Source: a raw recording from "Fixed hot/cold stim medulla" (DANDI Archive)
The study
Two-photon calcium imaging in live larval zebrafish while the water flowing past them is warmed and cooled, to ask how medulla neurons represent hot and cold.

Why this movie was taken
It is one of many; hindbrain planes were recorded one after another, each during its own run of the same temperature sequence. This is fish 90, plane index 12, 5 days post fertilisation, nac -/-; Elavl3-H2B:GCaMP6s. The indicator is in neuronal nuclei: each small spot is a nucleus, brighter when its neuron is active. One grey panel, aimed at the medulla; neighbouring regions may be included. 171 frames, 0-1068 s, each a 6.3 s average of 15 raw frames, so faster changes are blurred. Pixels 0.893 µm (field about 400 µm); 1.3 px smoothing, fixed contrast, gamma 0.75. No motion or bleaching correction; focus may drift, fine speckle is photon noise, and the picture may be rotated or mirrored. Approximate temperatures (°C): 24.9 at start; cooling 28-77 s to 18.6; warming to 25.3 by 103 s, then in steps to about 33.9 by 213-223 s; about 32.5 at 250-319 s; cooling to 18.6 by 413 s, cold to 497 s; about 25 at 542-625 s; about 32.4 at 661-732 s; cooling to 25.7 by 805 s; 18.4 by 922 s, cold to 970 s; 28.6 by 1006 s; 25.3 at 1050 s; 30.5 at end.

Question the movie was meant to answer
Which nuclei in this plane, if any, change brightness with water temperature, when, and where?

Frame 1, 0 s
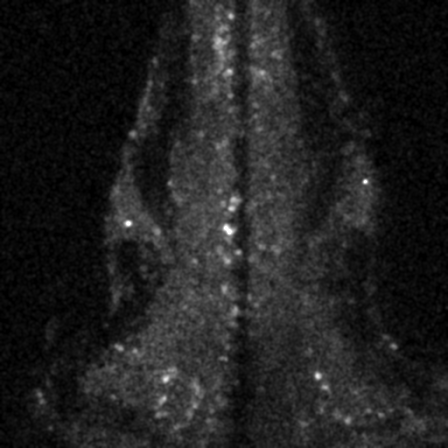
Neurons of the larval hindbrain fill this plane, their histone-tethered GCaMP6s marking nuclei while the dark lanes are the midline and probably nucleus-poor neuropil or fibre tracts. The tissue tapers at one end, likely toward the spinal cord, and broadens at the other, perhaps toward the cerebellum. The lateral strips of nuclei could be outer hindbrain or cranial ganglia; one plane cannot settle this.

In other larval zebrafish work, trigeminal sensory neurons detect water temperature and pass the signal to hindbrain circuits, which transform it and help set swimming. Firing admits calcium, and nuclear GCaMP6s follows it slowly, over seconds. The coming cooling and warming will test whether neurons report cold, heat or the direction of change; repeated episodes help separate thermal tuning from spontaneous activity.

At about 24.9 °C, before any imposed change, most nuclei are dim and barely resolved. A few stand out: a cluster beside the midline, mainly on one side, one very bright nucleus in each lateral territory, and scattered nuclei in the broad end. These neurons may be tonically active, but strong indicator expression or unhealthy cells would look the same, so this frame is only a baseline and shows no temperature response.

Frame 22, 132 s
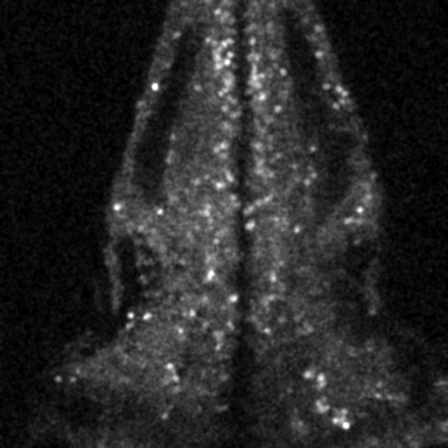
By 132 s many nuclei are brighter along both sides of the midline, in the tapering end and through mid-hindbrain. Current warmth does not explain this: the water regained about 25 °C by 103 s and has since eased to about 24 °C. It could be a delayed rebound after cold, but the tissue probably also moved in depth: the dark lanes and lateral strips change outline, and the paramedian cluster, bright through cooling and to 113 s, has largely vanished while other nuclei appear. The first frame is therefore a poor baseline for all the later ones.

Cooling brings a modest, reversible brightening. Nuclei on both sides of the broad end and in the tapering end brighten from about 50 s, peak near 75 s when the water is coldest, and fade by 100 s as it rewarms; the whole tissue gains and then loses about a fifth. These are weak cold candidates, because depth may drift with temperature. A pair of nuclei beside a lateral lane and a group in the broad end are already bright at 25 s, before cooling begins, so cold did not start them.

At 113 s several nuclei light up around the bright lateral nucleus on one side, just after rewarming, and most are gone by 119 s. This could be a brief response to the return of warmth or a passing depth.

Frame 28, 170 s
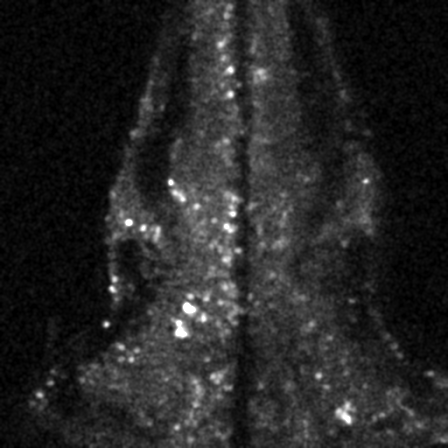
The plane now shows a different, strongly one-sided set of bright nuclei soon after a warming step that took the water to 30.7 °C at 160 s; it is now cooling slightly. Part of this turnover probably comes from the brain shifting or tilting through focus. A nucleus beside the midline fades by 144-151 s, and one in the same place is visible again at 157-163 s. By 170 s the lateral strips and dark lanes have changed shape too. Warming or attempted swimming could move the tissue this way, though neither cause is shown.

The paramedian nuclei of the tapering end fade from about 144 s as the water warms from 25 to 30 °C, so warmth does not drive them. From 163 s, nuclei brighten in mid-hindbrain on one side, and by 170 s two compact, very bright groups appear nearer the broad end. They could be neurons recruited as the water passed 30 °C, or cells that the shift brought into focus. The paramedian cluster lost by 132 s is back beside the midline by 170 s, separate from these groups, so some refocusing is likely. Nuclei at the far broad end stay bright throughout, arguing against warming as their trigger.

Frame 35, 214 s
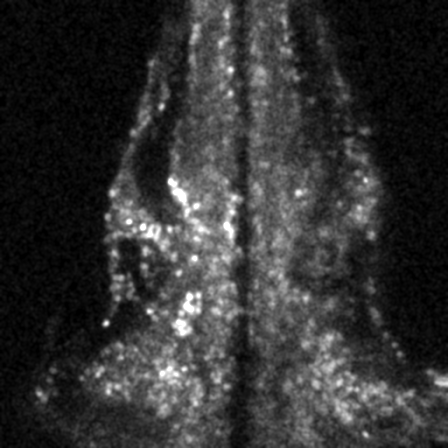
Neurons across much of the hindbrain become active almost together as the water reaches its hottest, about 33.9 °C. Little rises through 207 s, then within one frame the tissue brightens by about half, as nuclei light up on both sides of the midline, in the lateral strips and especially across the broad end. So abrupt a step, after stepped heating, suggests a threshold being crossed, perhaps by aversive heat or an attempted swim, rather than graded temperature coding. One episode cannot separate these.

Many landmark nuclei keep their positions, so sideways movement is not the cause. A depth shift may still contribute: new rows of nuclei appear along the tapering end's outer edges, and a bright group in the broad end, opposite the compact groups, is lost.

The two compact groups follow the water more closely. They fade from 176 to 201 s, while it cools from 30.7 to 28.8 °C, then brighten again by 214 s as it reheats. With their surroundings stable until 207 s, the fade looks like falling activity, lagging the water by several seconds as nuclear calcium would. They are good candidates for warmth coding.

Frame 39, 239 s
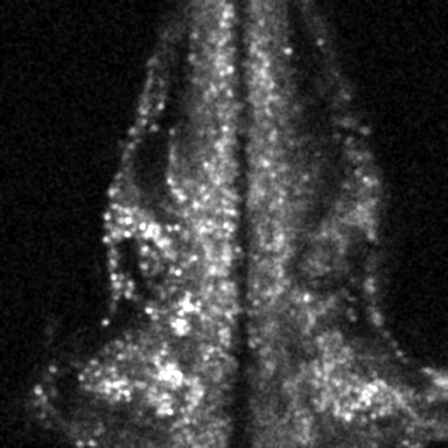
Hindbrain neurons stay strongly active while the fish sits near peak heat. The brain is probably also shifting between two depths: nuclei along both sides of the midline and in one lateral strip look sharp and bright at 226 and 239 s but dimmer at 220 and 232 s, while the tapering end's outer rows do roughly the opposite. Swimming attempts could rock the tissue this way, though none is shown. In both views, however, the tissue remains about half as bright again as just before the step at 214 s. A shift between two depths explains the flicker better than it explains this sustained rise, much of which is probably real firing.

The two compact groups flicker with the alternation, but only slightly compared with their fade before 214 s, so that fade still reads best as falling activity while the water cooled.

The row of nuclei beside the lateral dark lane is intense at 214 s and somewhat dimmer afterwards, yet it remains conspicuous, so a response confined to the hottest moment is not established. Broad-end nuclei brighten further and are at their brightest so far by 239 s on both sides, consistent with a sustained response to heat.

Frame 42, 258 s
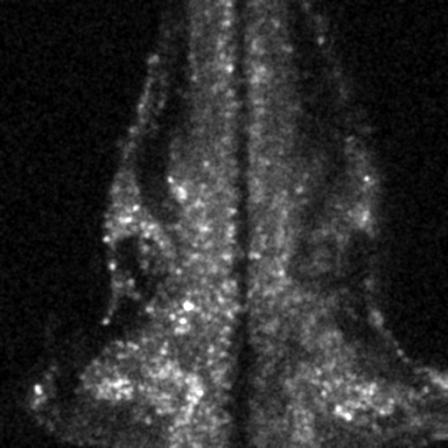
Hindbrain neurons quieten overall by 258 s as the water eases from its peak to about 32.5 °C. The tissue loses nearly a quarter of its brightness from 239 s, falling at each frame although the view still alternates, so waning activity is more likely than a depth change alone. The temperature fall is small, so neurons may be adapting to sustained heat. The dark lane beside one lateral territory still broadens and narrows, showing that depth continues to shift.

The short row of nuclei beside this lane behaves differently: it brightens through 251 s and remains conspicuous at 258 s while its surroundings fade. These neurons may be firing during sustained warmth, though a depth-dependent view of them is not excluded.

One of the two compact groups keeps a very bright nucleus while the other looks weaker. Broad-end neurons stay bright on both sides, though fewer stand out, consistent with a heat response that is beginning to decline.

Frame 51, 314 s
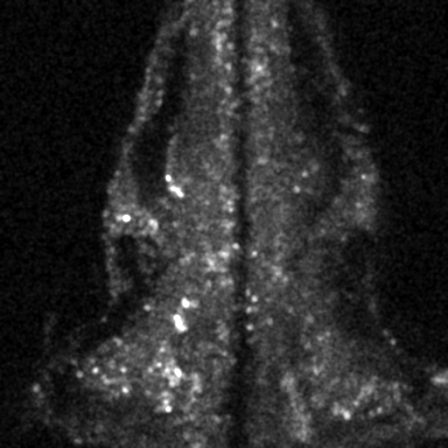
Water stays near 32.5 °C throughout this interval, so the changing pattern needs another cause, and the brain is still shifting in depth. The lateral strips and dark lanes take one outline at 258-264 s and again at 295-302 s, and another at 289 and 314 s. Comparing similar views, the general population of nuclei on both sides of the midline is dimmer at 302 s than at 264 s, and dimmer at 314 s than at 289 s. Activity may be subsiding as neurons adapt to steady warmth, though imperfectly matched depths could also contribute.

The row beside the lateral lane stands out, staying visible throughout and more intense at 314 s than at 289 s, which strengthens the case for sustained firing in warmth. The two compact groups fade between 295 and 302 s with little change in outline, then brighten sharply by 314 s as the view shifts. They may fire intermittently, but depth confounds the rise. The coming cooling should test whether the row depends on warmth.

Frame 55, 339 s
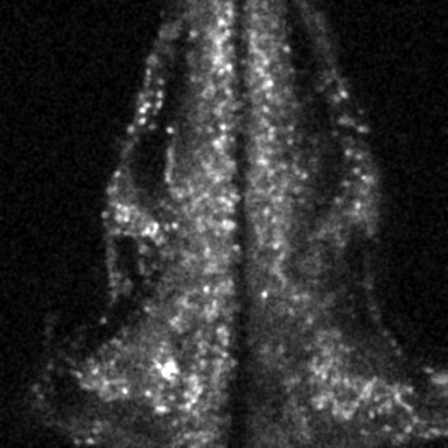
The hindbrain probably shifts to another depth by 339 s, about 20 s into cooling, so the sudden brightening of many nuclei is not clean evidence of a cold response. Paramedian columns, both lateral strips and the broad end gain sharp nuclei together, including a very bright broad-end group. A milder version at 327 s largely reverses at 333 s, although temperature is expected to fall steadily. Real recruitment by cooling or attempted swimming could still contribute.

The row beside the lateral lane remains bright at 327 and 333 s, then nearly vanishes in one frame. Nuclear GCaMP6s usually decays over seconds, and a bright lateral nucleus fades with the row, so loss from focus is more likely than silencing; its dependence on warmth remains untested.

The two compact groups dim from about 320 s, just as cooling starts, and are largely gone by 333 s, when the water has reached about 30.5 °C. The row stays bright over the same frames and outlines change little, so their decline is probably falling activity as warmth is withdrawn, matching their earlier fade when the water cooled toward 29 °C.

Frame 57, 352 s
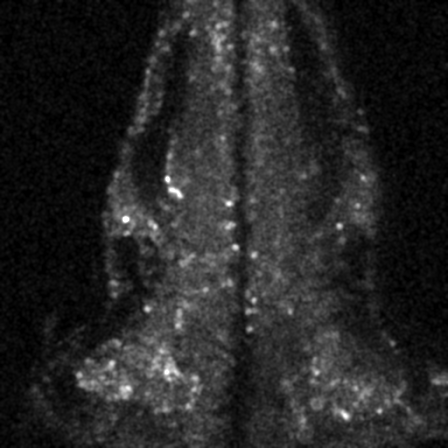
The brain is probably returning toward its earlier depth as the water cools through roughly 28 °C, so the loss of bright nuclei from both paramedian columns, the lateral strips and much of the broad end is not clean evidence that cooling silences them. The row beside the lateral lane and the bright lateral nucleus reappear together by 346 s and remain intense at 352 s, supporting the reading that they had left focus rather than stopped firing.

The row's brightness well into cooling weakens my suggestion that its neurons depend on sustained heat. They could be tonically active, strongly expressing the indicator, or slow to lose calcium; colder water will be a better test.

Several isolated nuclei along both sides of the midline and a small group in the broad end stand out by 352 s. They might be recruited by cooling, but they emerge as the tissue changes depth, so they are only weak candidates until a cold response repeats.

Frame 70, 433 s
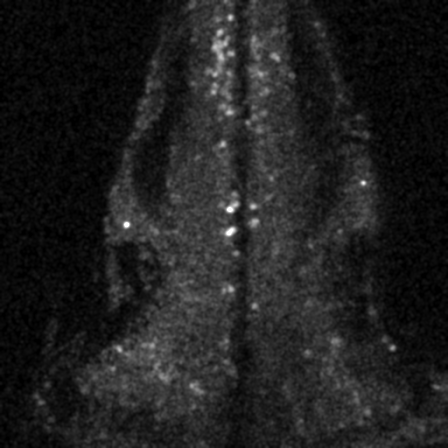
Neurons of the broad end quieten as the water falls to 18.6 °C. Those on one side go first, and a dense clump on the other stays bright until about 414 s before fading by 433 s; by then the broad end is close to its level before the heating. This probably reflects less firing in cold after the heat response, outlasting the warmth itself, though drift could contribute.

Paramedian neurons of the tapering end stand out on one side from about 377 s, are strongest near 400 s and then weaken somewhat by 433 s, while their opposite neighbours hardly change. They also brightened in the first cooling, but were about as bright at 132 s in water near 24 °C, so they are only weak cold candidates, and the brain is still drifting in depth.

The nuclei hugging the midline in mid-hindbrain, with one intense nucleus in each lateral territory, resemble the 0 s pattern. They are probably the original cluster returning to focus, since it was already bright before any cooling.

The row beside the lateral lane disappears between 364 and 377 s. The bright lateral nucleus dims too but recovers by 408 s; the row does not, so its neurons may have fallen silent in the cold, or focus returned to a different depth.

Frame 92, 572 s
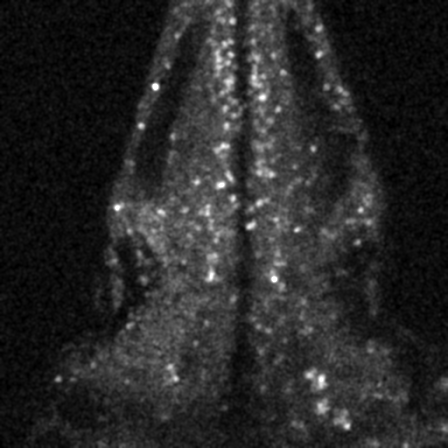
The hindbrain is at its quietest in the steady cold: through 452-528 s the tissue is dimmer than at any other time so far, with little more than the midline cluster, tapering-end nuclei and a few others standing out. Paramedian neurons of the tapering end stay bright on one side to 503 s and dim modestly by 528 s during rewarming, while outlines change little. But they are bright again by 572 s at 25 °C, on both sides, which argues against a cold-specific role. One lateral nucleus fades from about 477 s, still in the cold, and is gone by 528 s, so it does not simply track temperature.

The midline cluster persists through cold and rewarming, supporting tonic activity or strong expression. Its two sides diverge, one nucleus fading while its opposite neighbour brightens, perhaps as the brain slowly tilts.

Between 547 and 572 s, with water steady near 25 °C, nuclei brighten across the hindbrain, including groups in one side of the broad end. The view and the active nuclei closely repeat those at 132 s, also about a minute after water began to rewarm from cold. Rebound firing could produce this, but most of the cluster vanishes and outlines change, so a returning depth is at least as likely. Unlike the step at 214 s, this rise is gradual and leaves most of the broad end dim.

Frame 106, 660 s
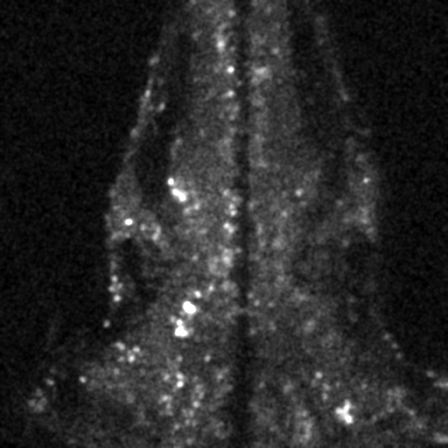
Two compact groups of neurons light up again as the water warms, dim through 647 s and intense by 653 s, near 31 °C. They appeared at a similar temperature in the first warming, and they were dark in cold and mostly dim at 25 °C, so their firing probably does rise with warmth. The row beside the lateral lane and the bright lateral nucleus are also prominent by 660 s, but two nuclei at the row's position were already bright by 635-641 s, near 28 °C, and much earlier in cooler water too, so the row is less clearly tied to heat. The lateral strips and dark lanes change outline after 647 s, so the brain probably also moved back to an earlier depth, and refocusing may help all these groups return.

Before that, outlines change little. At steady 25 °C, a matching pair of nuclei either side of the midline fades from 584 s, and a lateral pair is bright from 584 to 616 s but gone by 628 s, suggesting spontaneous activity or slow drift. One broad-end group stays bright during warming while its neighbours dim, and persists at 660 s, making it a modest warm candidate.

Paramedian neurons of the tapering end remain bright at 25 °C and into warming, which weakens any cold-specific reading, unless these are different nuclei at another depth.

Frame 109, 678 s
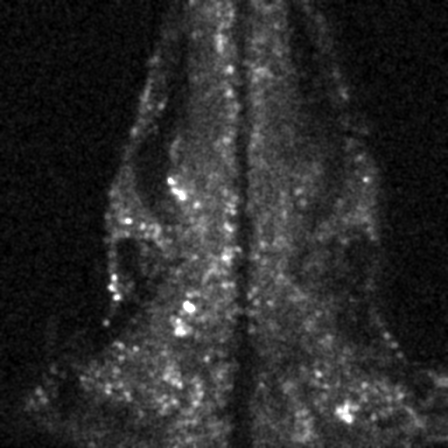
At steady 32.4 °C, the warm-period neurons remain bright: the row beside the lateral lane, the bright lateral nucleus, both compact groups and the broad-end group can all be followed from 660 to 678 s. This favours sustained activity in warmth over a brief response to rising temperature, but tonic firing or strong expression would look the same without a matched cooler view.

A second population appears only briefly. Nuclei between the compact groups and the midline brighten at 666 s, spread by 672 s along with clumps in the same side of the broad end, then largely fade by 678 s. Landmarks hold their sideways positions, so local firing, perhaps linked to attempted swimming, is possible. But the row and the broad-end group dim at 672 s and recover together, so a brief depth shift or tilt is more likely.

The broad end keeps more visible nuclei on both sides at 678 s than at 660 s, which could be slow recruitment in warmth or incomplete return to the earlier depth.

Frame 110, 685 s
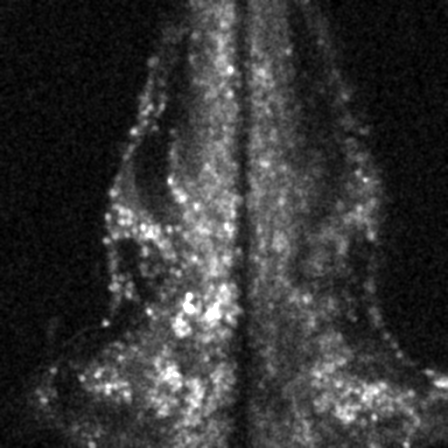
Hindbrain neurons surge together at 685 s, repeating the abrupt step of the first heating: within one frame the tissue brightens by about a third, across both halves of the broad end, the lateral territories and the midline columns. The water has held near 32.4 °C for over 20 s, so crossing one fixed water temperature is not the trigger. A delayed response to accumulated heat, or an attempted swim provoked by it, is more likely.

The depth probably shifts as well, toward that glimpsed at 672 s. The row beside the lateral lane, the bright lateral nucleus and the compact broad-end group weaken together, and a faint curved tissue edge appears outside the broad end, which firing would not explain.

The second population between the compact groups and the midline returns as a dense bright cluster, more than doubling in brightness on one side while the matching place across the midline stays dim. That could reflect a tilted brain, or real lateralised firing of the kind linked to turning in other larval zebrafish work (PMC4841782); no movement is recorded here. Both compact groups remain bright through the shift, consistent with sustained activity in warmth.

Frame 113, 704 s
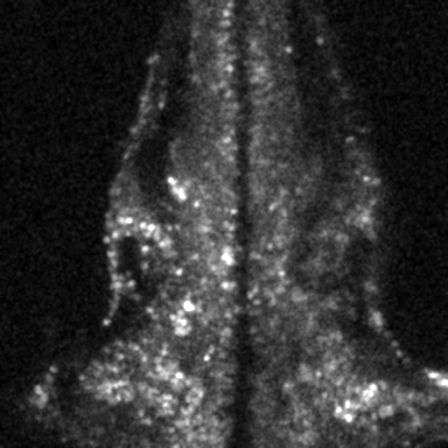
Hindbrain activity comes in bouts while the water stays near 32.4 °C: the tissue dips slightly at 691 s, reaches its brightest of the whole recording so far at 697 s, and falls back by 704 s. At 697 s the broad end, lateral strips and midline columns all share in the rise. A depth shift between two views contributes, as near the first peak, but intermittent firing across the population, perhaps tied to attempted swimming, is likely too.

The neurons between the compact groups and the midline probably fired most strongly around 685 s. Their dense bright cluster is much dimmer by 691 s. At 697 s the lateral strips, dark lanes and a bright broad-end clump largely regain their 685 s appearance, and this region brightens again, but more diffusely and less intensely. The incomplete return in a similar view favours a real local burst over refocusing alone, although the depths may not match exactly.

By 704 s the broad-end clump breaks up, nuclei hugging the midline sharpen, and the row beside the lateral lane becomes intense. The compact groups stay bright through these swings, consistent with sustained activity in warmth or strong indicator expression.

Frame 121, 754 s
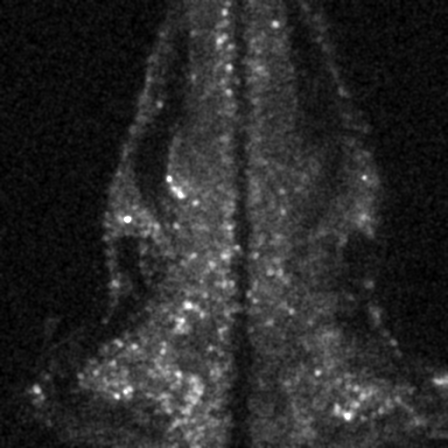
Neurons across the hindbrain lose some of their brightness as cooling gets under way (roughly 30 °C by 754 s), but part of the decline precedes it. The nuclei hugging the midline fade by 710 s, and those around the dark gap in one lateral territory dim by 722 s, both in steady warmth. Fading firing or slow drift could explain these changes; cooling cannot.

Both compact groups stay bright through 748 s and weaken by 754 s, when broad-end nuclei are dimmer too. This could be an early loss of warmth-related activity, but the lateral strips thin and a faint tissue edge reappears outside the broad end, so a depth shift probably contributes.

The row beside the lateral lane narrows but remains intense, as it did early in the previous cooling, and one lateral nucleus stands out as its neighbours fade. Modest cooling evidently does not silence these neurons; colder water is the better test. Paramedian nuclei of the tapering end look sharper by 754 s while the water is still warm, further weakening a purely cold-specific reading.

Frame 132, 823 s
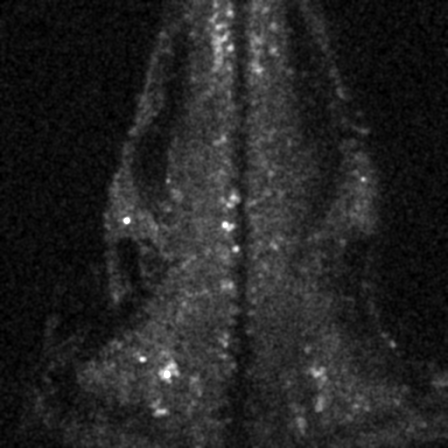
Neurons of the broad end fade unevenly as the water cools toward 25 °C, leaving matching groups on both sides of the midline. A dense clump on one side is bright late in the warm hold, dips near 754-766 s, brightens again by 779 s and stays intense to 823 s. A clump in the same place outlasted its neighbours in the previous cooling too, so these neurons keep firing, or keep their calcium, after heat is withdrawn. Having been bright in warmth as well, they are not simply cooling-driven. Refocusing contributes: at 779 s nuclei sharpen widely, the midline cluster appears, and the row beside the lateral lane and the two compact groups fade together, then partly return at 785-792 s. The clump persists through that reversal, so depth alone explains it less well.

The compact groups are gone from 798 s, at about 26 °C, and fell in the previous cooling as well, which supports their dependence on warmth. The row fades over the same frames while the midline cluster strengthens, so silencing and lost focus remain inseparable.

From 798 to 823 s outlines change less. Paramedian neurons of the tapering end neither strengthen nor fade clearly while other broad-end nuclei dim, so they add no new evidence for cold coding.

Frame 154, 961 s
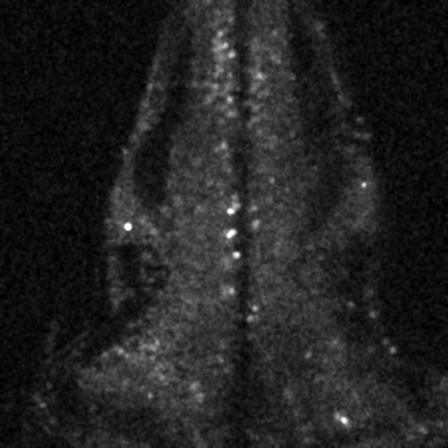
Broad-end neurons on both sides of the midline quieten early in this interval: the bright groups at 823 s are almost gone by 848 s, while the water is nearly steady at about 25 °C and the lateral strips and midline cluster change little. Falling activity is therefore more likely than lost focus, and further cooling is not its cause; it looks like the end of a slow response to the earlier warmth. A small tilt is possible because a few nuclei appear across the midline.

As the water then cools from 24.6 to 18.4 °C, the tissue brightens by about a tenth to 917 s, with nuclei reappearing on both sides of the broad end, and eases again by 961 s in steady cold. This repeats, more weakly, the rise during the first cooling and could be a transient response to falling temperature. The view also resembles that earlier one, so drift may account for part of it.

Paramedian neurons of the tapering end stay visible into steady cold, but less brightly than in the previous cold or at 25 °C, so they do not track cold. The bright lateral nucleus dims near 885 s and recovers by 917 s, probably a brief depth shift. A broad-end group opposite the compact groups' side brightens from 904 s and persists in the cold, so cold does not silence that whole population.

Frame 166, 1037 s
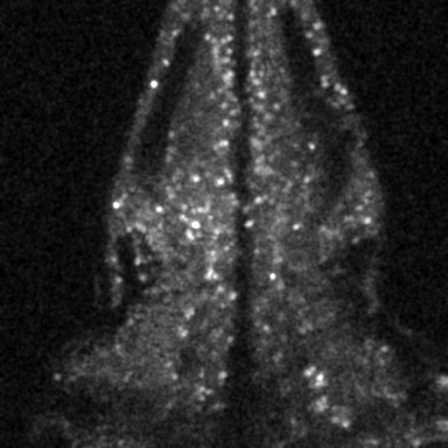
The two compact groups of neurons light up once more with warmth. Dark through the cold, they appear by 1024 s after the water has held near 28.9 °C, are intense at 1030 s and weaken by 1037 s as it cools. They do so in a view resembling those at 125 and 602 s, when they were dim at about 25 °C, so refocusing alone explains this poorly and they are now the best warm candidates.

Neurons in one lateral territory are another candidate. Several light up around the bright lateral nucleus by 999 s, near 26 °C, while that nucleus and the midline cluster hold their positions. A similar lateral group appeared at 113 s and again at 547 s, each time after rewarming from cold. Warmth-driven firing is plausible, but the tissue drifts through a similar view each time.

From 1011 s the midline cluster fades, the lateral strips thicken and the dark lanes change outline, so the brain probably moves in depth. Many nuclei then brighten across the tissue at 1037 s, with outlines nearly steady since 1024 s, so much of this last rise is probably firing. It resembles the patterns at 132 and 572 s, again about a minute after the water began to rewarm.

Paramedian neurons of the tapering end dim by 986 s during rewarming, but many nuclei there are bright at 1037 s, so cold specificity is not supported.

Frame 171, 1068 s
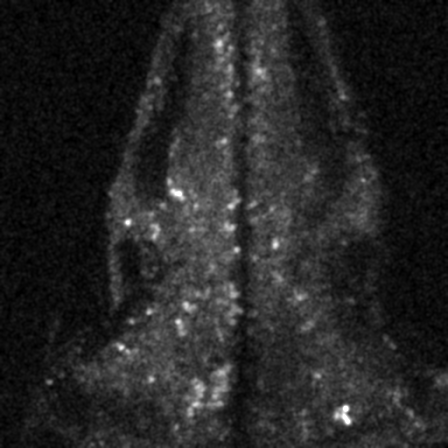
Much of the 1037 s surge was probably a transient bout of firing: mid-hindbrain nuclei dim by 1043-1049 s while the lateral strips and a bright nucleus in one strip change little. A short one-sided chain toward the broad end brightens at 1043-1049 s and fades by 1055 s, around the 25 °C low. A similar chain appeared at 163 and 653 s, so it may be brief local activity or a structure the drifting brain passes through.

The two compact groups fade to dim by 1043-1049 s as the water falls to about 25 °C and partly return from 1055 s as it rewarms, following temperature once more.

The row beside the lateral lane begins to return at 1049 s, near the 25 °C low, and is bright by 1055 s, before much rewarming. That weakens its heat tuning and favours refocusing, as the strips then thin and lose nuclei. The compact broad-end group also strengthens by 1055 s and persists.

By 1068 s, near 30 °C, a clump beside the midline in the broad end lights up on one side, while the row and compact broad-end group hold steady. It could be warmth-recruited, but one final frame cannot show that. No single nucleus has been followed at fixed depth through every temperature step, so even the compact groups remain candidates until motion is corrected.

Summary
Larval zebrafish sense water temperature through neurons outside this plane; in other work, trigeminal signals reach hindbrain circuits that shape swimming. Here, nuclear GCaMP6s reports the activity of hindbrain neurons slowly, and temperature, spontaneous firing and tissue depth all alter which nuclei look bright.

First cooling (28-77 s) brought a modest, reversible brightening, about a fifth across the tissue. Heating brought an abrupt, widespread surge by 214 s, strongest in the broad end and lateral strips, which waned while the water stayed at 32.5 °C. The second heating repeated it at 685-697 s, and the tissue was dimmest in steady cold (452-528 s). Two compact groups lit up by 170 s, faded as the water eased toward 29 °C, and returned in the main heatings (214 and 653 s) and again at 1024-1030 s; they faded in each cooling. A row beside the lateral lane was bright in warmth and lost as cooling deepened. Many nuclei brightened at 132, 572 and 1037 s, each about a minute after rewarming from cold began.

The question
Partly answered. At population level, activity rises in heat and falls in cold, twice. Two neighbouring planes of this fish also brighten in heat, one closely in step, while another larva imaged in a different plane brightens in cold, so a general optical effect of temperature is an unlikely explanation. Among small groups, the two compact groups on one side, toward the broad end, are the best warm candidates: bright near 29-34 °C in four episodes, mostly dim at 25 °C and dark in cold. In roughly similar views they are dim at 0 s (24.9 °C) and 414 s (18.6 °C) but bright near 188 s (29 °C). The row is weaker: two nuclei at its position were bright between 25 and 19 °C early on, and it returned near 25-27 °C at the end. One broad-end clump outlasts both warm periods by up to 100 s. Tapering-end neurons are not cold-specific, being about as bright at 25 °C. No nucleus was followed at fixed depth throughout, so single-cell tuning remains unproven.

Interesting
1. The brain drifts with temperature: its in-plane position swings by about 6 µm, lagging the water by roughly 100 s, and other planes of the same fish repeat this. Thermal expansion of the mount or tissue, or muscle tone, could cause it. Fairly sure it is tied to temperature, unsure how; test with a non-calcium nuclear label, depth stacks at each temperature, and a paralysed or dead fish.

2. The widespread surge came within about 10 s of peak heat first, but more than 20 s after reaching 32.4 °C the second time. At 685 s neurons between the compact groups and midline surged on one side only, and returned less intensely at 697 s. Heat may build up until it provokes a motor bout, such as attempted turning. Moderately sure of firing, unsure of its role; test with tail or motor-nerve recording.

3. The nuclei active at 132, 572 and 1037 s look much alike, each about a minute after rewarming began. This could be rebound firing after cold, or the drifting brain passing the same depth. Low confidence; test by rewarming at a motion-corrected, fixed depth.

